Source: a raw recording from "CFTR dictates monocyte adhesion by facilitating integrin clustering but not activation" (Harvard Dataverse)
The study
The authors examine how the chloride channel CFTR, which is mutated in cystic fibrosis, affects monocyte adhesion and the integrins involved. In this assay, monocytes are recorded in a flow chamber with or without the chemokine CCL2 and with 0, 10 or 50 µM CFTR inhibitor.

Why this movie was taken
It is one of many short fields recorded to compare these conditions. Here there is 50 µM inhibitor (compound and timing not recorded) and no CCL2 (inferred from the folder label). The paper describes a chamber coated with P-selectin and ICAM-1. The cell source for this assay is not recorded; other parts of the study use human blood monocytes. The image is a single panel of transmitted light with DIC-like relief; nothing is fluorescently labelled, so integrins cannot be seen. Dark bands at top or bottom appear to be channel walls. Flow is inferred to run right to left; shear stress and time since perfusion began are unknown. There are 30 raw frames, 0.1 s apart (inferred), covering 0 to 2.9 s, at about 0.97 µm per pixel (inferred), with no registration or shading correction. 'Adherence' names the assay, not each cell's behaviour.

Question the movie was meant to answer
How do monocytes in this field behave under flow with the inhibitor and without CCL2?

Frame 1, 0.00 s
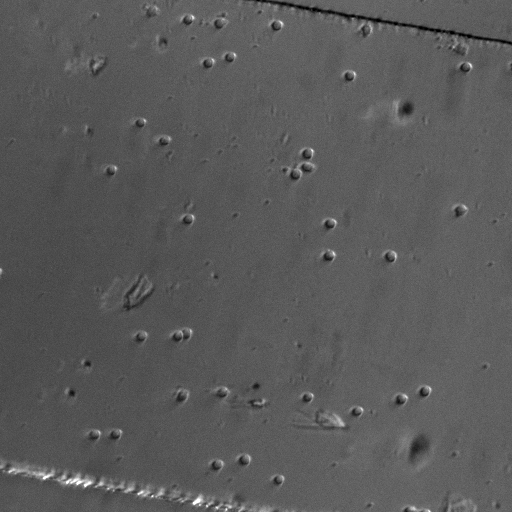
Monocytes leave the bloodstream by a sequence this chamber rebuilds in part. P-selectin on the floor forms fast, short-lived bonds with PSGL-1 on the cell's microvilli, slowing it into tethering and rolling. ICAM-1 then offers a ligand for β2 integrins such as LFA-1 and Mac-1, which hold firmly only once signalling inside the cell shifts them to extended, high-affinity forms. CCL2, acting through CCR2, normally supplies that trigger. Here it is apparently absent and CFTR is inhibited, so the movie probes whether losing chloride channel activity changes how the cells hold on without that chemokine cue. Integrin state can only be inferred from motion.

At this moment roughly three dozen cells lie in the focal plane between the channel walls, so they are at or very near the coated floor. Most are single, with a few pairs and one group of three, where one captured cell may have helped catch another. Nearly all are compact and round, with no broad lamellipodia, so they have not visibly spread or begun to crawl. Rolling, briefly tethered and arrested cells can all look like this, and so can cells drifting close to the floor. A single frame therefore shows cells near the substrate, not firm adhesion; displacement in the coming frames must separate these states.

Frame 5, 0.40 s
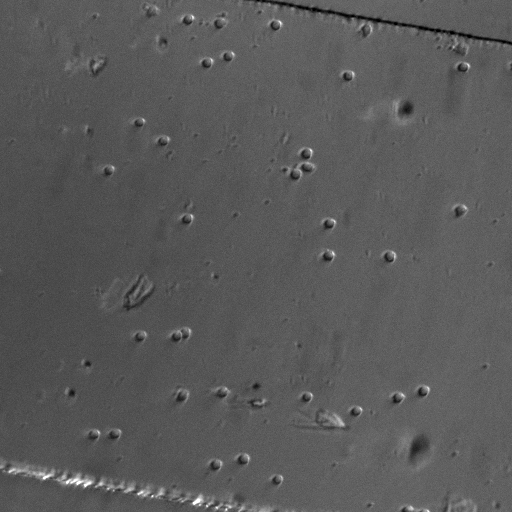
The field now separates into slow movers and cells that hold. Many monocytes creep downstream along the channel while debris fixed to the floor stays put. The fastest, one near the upper wall and one in the downstream-side member of a pair near the lower wall, shift about a quarter of a cell diameter in 0.4 s; most other movers shift about a tenth. Cells carried freely beside a floor under typical shear would usually travel much farther, so this slow travel suggests rolling, probably on P-selectin–PSGL-1 bonds that break behind the cell as new ones form ahead. Rotation is not resolved and the shear is unknown, so drift in weak flow remains possible.

Several cells show no clear displacement, including the lower two of the group of three, whose upper neighbour inches downstream. Different behaviour side by side points to differences in each cell's bonds. The still cells may be integrin-arrested or only pausing on selectin tethers; 0.4 s cannot decide, and without comparison fields neither state can be assigned to the inhibitor.

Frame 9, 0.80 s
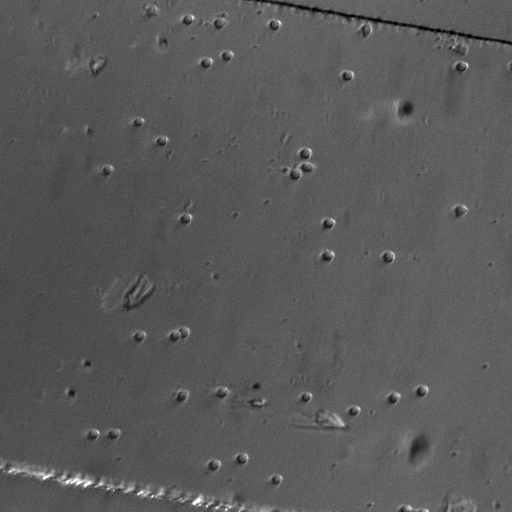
The moving monocytes keep travelling downstream at much the same slow pace, and none visibly detaches, newly arrests or spreads. The downstream member of the pair in the lower row remains fastest, covering about 4 µm (roughly 10 µm/s) and pulling away from its neighbour. Its upstream edge is drawn into a point, as if a tether behind it were carrying load, although no tether is resolved. Most other movers advance only 0.5–2 µm, about 1–5 µm/s. These speeds are inferred, but they are close to the roughly 5 µm/s reported for mouse neutrophils rolling on P-selectin at higher shear (PMC4928115). Nothing carried freely in the fluid is seen passing, so the flow itself cannot be gauged and weak flow remains possible.

The touching pair in the lower half moves as a unit, so its cells may be adhering to each other as well as to the floor. Several cells, including the lower two of the trio, have now stayed put for 0.8 s. That persistence makes stable attachment more plausible, although selectin tethers could still account for it, and the inhibitor's contribution remains unknown.

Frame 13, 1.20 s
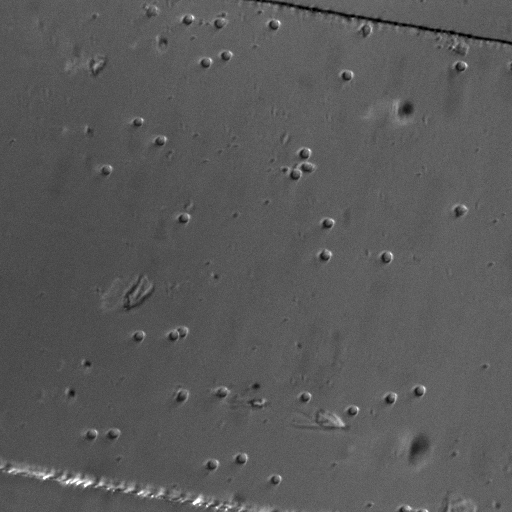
The leading monocyte lurches and is then recaptured, the first clear stop-start step of a rolling cell here. The downstream cell of the lower-row pair moves about 1.7 µm in the first 0.1 s (roughly 17 µm/s), then slows to about 2–3 µm/s. The pointed rear it trailed until 0.8 s is blunt by 0.9 s, as if a load-bearing tether behind it had let go. In rolling mouse neutrophils, a breaking tether produces just such a forward microjump (PMC4928115). No tether is resolved here, so rotation of the cell could also explain the change of outline.

Most other movers cover about 0.5–2 µm, the faster mid-channel cells a little over 2 µm, and no holder starts to move. The lower two cells of the trio have now held for 1.2 s, as have a few isolated cells. At least two holders, the trio's oval member and a pear-shaped cell toward the upstream side, are less round than the rollers. They may have a broader or tighter contact with the floor, probably through integrins, but neither visibly changes shape, so this is not evidence of active spreading. Any chemokine-independent integrin activation, or effect of CFTR inhibition on it, remains untested here.

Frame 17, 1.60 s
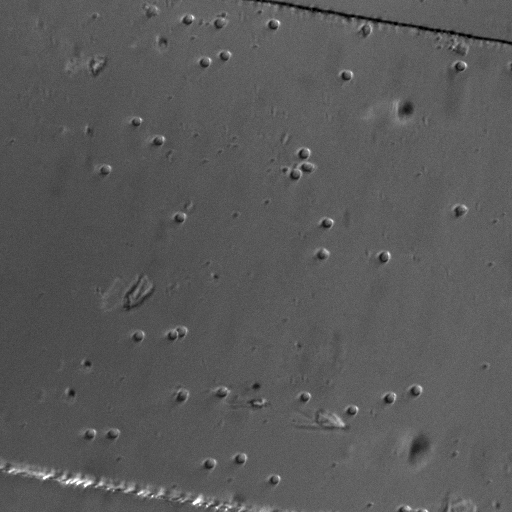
The rolling monocytes show uneven speed, as expected when few bonds carry the load and one dissociating lets the cell lurch before the next catches. The lead has passed to the downstream mid-channel cell, which covers about 4 µm in 0.4 s (roughly 10 µm/s), while the earlier leader in the lower row advances only about 1 µm. Two neighbouring mid-channel cells and the most upstream cell of the lower row creep at first, then make about half or more of their 2–3.5 µm advance in the last 0.1 s, two of them reaching nearly 20 µm/s. Most other movers do not speed up at that moment, so stop-start rolling fits better than a field-wide flow pulse, although a local disturbance could move these three together.

One of the two mid-channel cells also softens in outline during its burst, perhaps by rotating or lifting slightly, although movement during the exposure would look similar. The touching pair still travels together. The trio's lower two cells and the pear-shaped cell have held for 1.6 s, strengthening the case for stable attachment without showing that integrins provide it. No monocyte visibly detaches or spreads.

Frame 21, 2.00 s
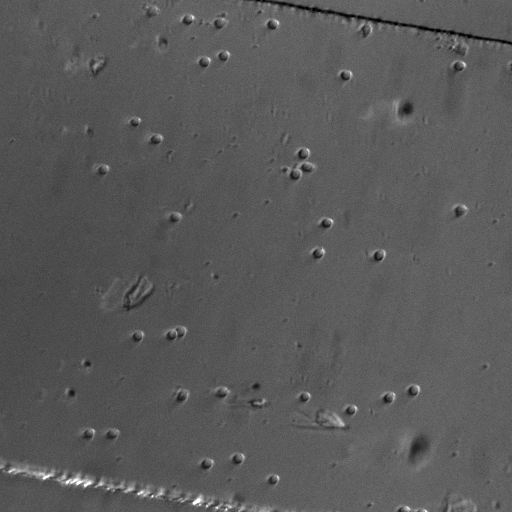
The rolling monocytes again show uneven speed, which fits a cell slipping when a load-bearing P-selectin–PSGL-1 bond lets go and slowing as new bonds catch. Two neighbouring mid-channel cells advance about 5 and 4 µm, with roughly half of that in the first 0.1 s (20–25 µm/s) before both drop to a creep. This continues the burst they began just before 1.60 s. Each cell looks soft only around its fastest step and is sharp again as it slows, perhaps because it rotated or settled closer to the floor, although movement during the exposure could also blur it. A brief local disturbance could explain their matching timing: the most upstream lower-row cell, which surged with them just before 1.60 s, is slowing too. Most other rollers keep their pace, which argues against a field-wide flow pulse.

Another mid-channel cell, farther downstream, covers about 5 µm more steadily, accelerating toward 18 µm/s by the end, while the earlier leader in the lower row slows to about 1 µm. The touching pair still creeps together. The trio's lower two cells and the pear-shaped cell have held for 2 s, and no roller clearly joins them in arrest.

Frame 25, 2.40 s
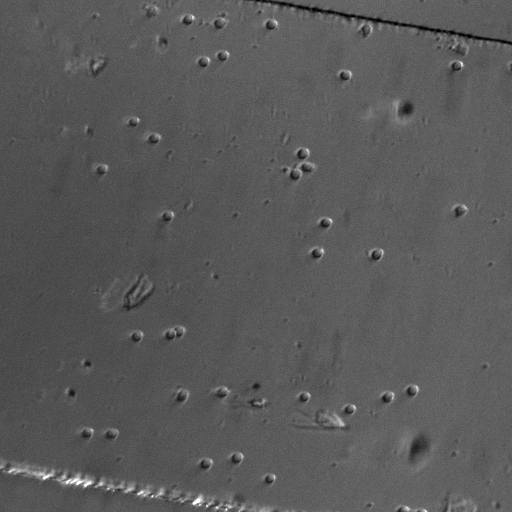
One rolling monocyte now gives the clearest slip and recapture so far. The mid-channel cell that had been accelerating advances about 7 µm, nearly half of it in the first 0.1 s (roughly 30 µm/s). It then slows to about 10–15 µm/s, still moving and not arrested. Its outline, soft at 2.0 s, sharpens during that first step, while other cells keep their focus. The cell may therefore have rotated or dropped closer to the floor, where more PSGL-1 could re-engage P-selectin, although its own speed during the exposure could also have softened it. A brief loss of most load-bearing bonds is the likeliest cause, but the bonds are not visible.

Most other rollers creep only 0.5–2 µm, and the cell nearest the lower wall covers about 3.5 µm, so no flow pulse drove them all. The touching pair still travels together. The trio's lower two cells, the pear-shaped cell and two isolated holders in the lower half have not clearly moved. Nothing visibly detaches or spreads, and no roller converts to arrest in this short window.

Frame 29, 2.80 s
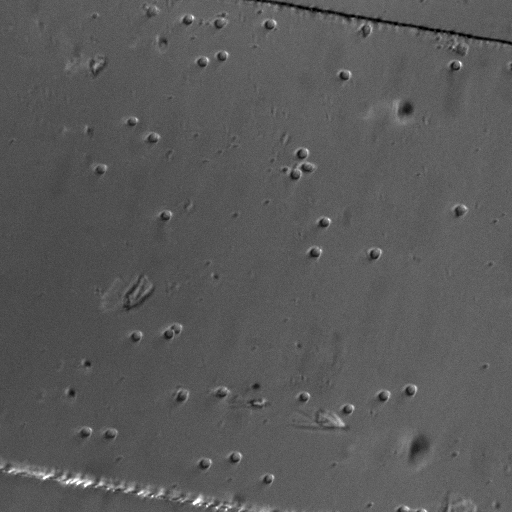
The roller that slipped in the last interval is now well recaptured. The downstream mid-channel cell advances only about 2 µm, mostly early, and is nearly stalled by the end, at about 2 µm/s. This supports the view that fresh selectin bonds caught it after a brief loss of load-bearing ones, but a pause this short is not integrin arrest. The fastest single cell is now the lower-row cell that led early and then slowed. It covers nearly 4 µm, peaking near 17 µm/s between 2.6 and 2.7 s, while its neighbours move 1–2 µm. The same cell has therefore gone from fast to slow to fast, as intermittent bond failure would produce, so speed varies within a cell as well as between cells.

The touching pair no longer moves as a rigid unit. Its upstream member swings sideways around its partner by about 10°, mostly between 2.5 and 2.7 s, without separating. The two probably adhere to each other, perhaps through L-selectin and PSGL-1, with flow pivoting the less anchored one.

The trio's lower two cells and the pear-shaped cell have held for 2.8 s. No cell visibly detaches or spreads. Slow rolling and stable holding thus coexist here, but the inhibitor's effect requires the comparison fields.

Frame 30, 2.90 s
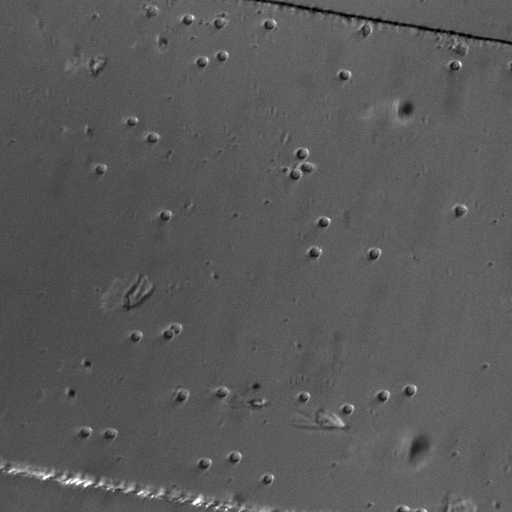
The rolling monocytes carry on with no change of state in this last 0.1 s. Two neighbours in the lower row and the most upstream of the three central cells each slip about 0.5 µm downstream, while most other rollers move 0.2–0.3 µm. Steps this small are only a little above the measurement limit, but their direction fits continued turnover of P-selectin–PSGL-1 bonds. The touching pair keeps its new orientation and stays joined, so the cell-cell contact has survived the pivot.

The trio's lower two cells and the pear-shaped cell have now held for the whole 2.9 s. That fits stable attachment, perhaps through β2 integrins on ICAM-1, but long-lived selectin tethers remain possible.

Across the movie, then, inhibited monocytes without CCL2 roll slowly or hold, and none visibly detaches, spreads or clearly passes from rolling to lasting arrest. Whether CFTR inhibition shifts that balance needs the matched fields and longer recordings.

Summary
This chamber separates two stages of monocyte capture. P-selectin–PSGL-1 bonds form and break quickly, permitting rolling, while activated β2 integrins can hold cells on ICAM-1. At 0 s, roughly three dozen compact cells lay near the floor. By 0.8 s they had divided into about 25 slow movers and about nine holders, and the division persisted to 2.9 s.

Over the whole movie, most movers travelled about 3–18 µm downstream, averaging roughly 1–6 µm/s with a median near 3 µm/s. One mid-channel cell covered about 22 µm. It slipped at roughly 30 µm/s early in the 2.0–2.4 s interval, then nearly stalled by 2.8 s, as if load-bearing selectin bonds failed and new ones caught it. A lower-row cell trailed a pointed rear until 0.8 s, lurched as that rear became blunt by 0.9 s, crept, then sped up again at 2.6 s. Two mid-channel neighbours and a lower-row cell surged between 1.5 and 1.7 s. A touching pair rolled while its upstream cell swung about 10° around its partner, mostly at 2.5–2.7 s. The trio's lower two cells and a pear-shaped cell held throughout. No cell visibly detached, spread or passed from rolling to lasting arrest.

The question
The movie answers the question partly. With inhibitor and without CCL2, most monocytes here move slowly downstream, consistent with selectin rolling, and a minority hold. Comparing 0 with 2.9 s shows the two groups most clearly. The frames from 0.8 to 2.8 s show the uneven speed that favours rolling over simple drift.

The movie cannot show whether holders use integrins or long-lived selectin tethers, because neither is labelled and 2.9 s is too short to establish firm arrest. In neutrophils, PSGL-1 binding P-selectin can itself activate nearby β2 integrins within a second (PMC9692129), so holding without CCL2 need not mean selectin alone. Nor can this field show what CFTR inhibition changes, since the scarcity of arrest could simply reflect absent CCL2. Two same-day fields with neither CCL2 nor inhibitor also contain slow movers (median about 2.6 and 3.1 µm/s) and holders, so nothing here marks slow rolling as an inhibitor effect. In one field with CCL2 and 10 µM inhibitor almost every cell stays put, which would fit chemokine-driven arrest, but its flow is unverified. Matched fields, known shear and longer recordings are needed.

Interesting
1. Two neighbouring mid-channel cells and one lower-row cell surged almost together at 1.5–1.7 s while most other movers kept their pace. A local flow disturbance or patchy P-selectin could link them, but across all movers the timing of bursts is no more clustered than chance. Confidence in a link is low. Tracking many cells alongside flow-tracer beads, then staining the floor for P-selectin, would separate these.

2. The touching pair stayed joined while pivoting. A slight turn is already visible by 0.8 s and later relaxes before the sharper swing. Monocytes may bind each other through L-selectin and PSGL-1, helping capture neighbours. Confidence is high for the pivot and low for the molecules; L-selectin or PSGL-1 blocking antibodies would test it.

3. Several holders sit near the upper wall, although a roller travels beside them and cells near the lower wall move. Lower wall shear alone therefore explains this poorly; uneven coating or differences between cells may contribute. Confidence is low to moderate. Mapping flow and coating, with β2-integrin blockade and monocyte-subset staining, would test it.

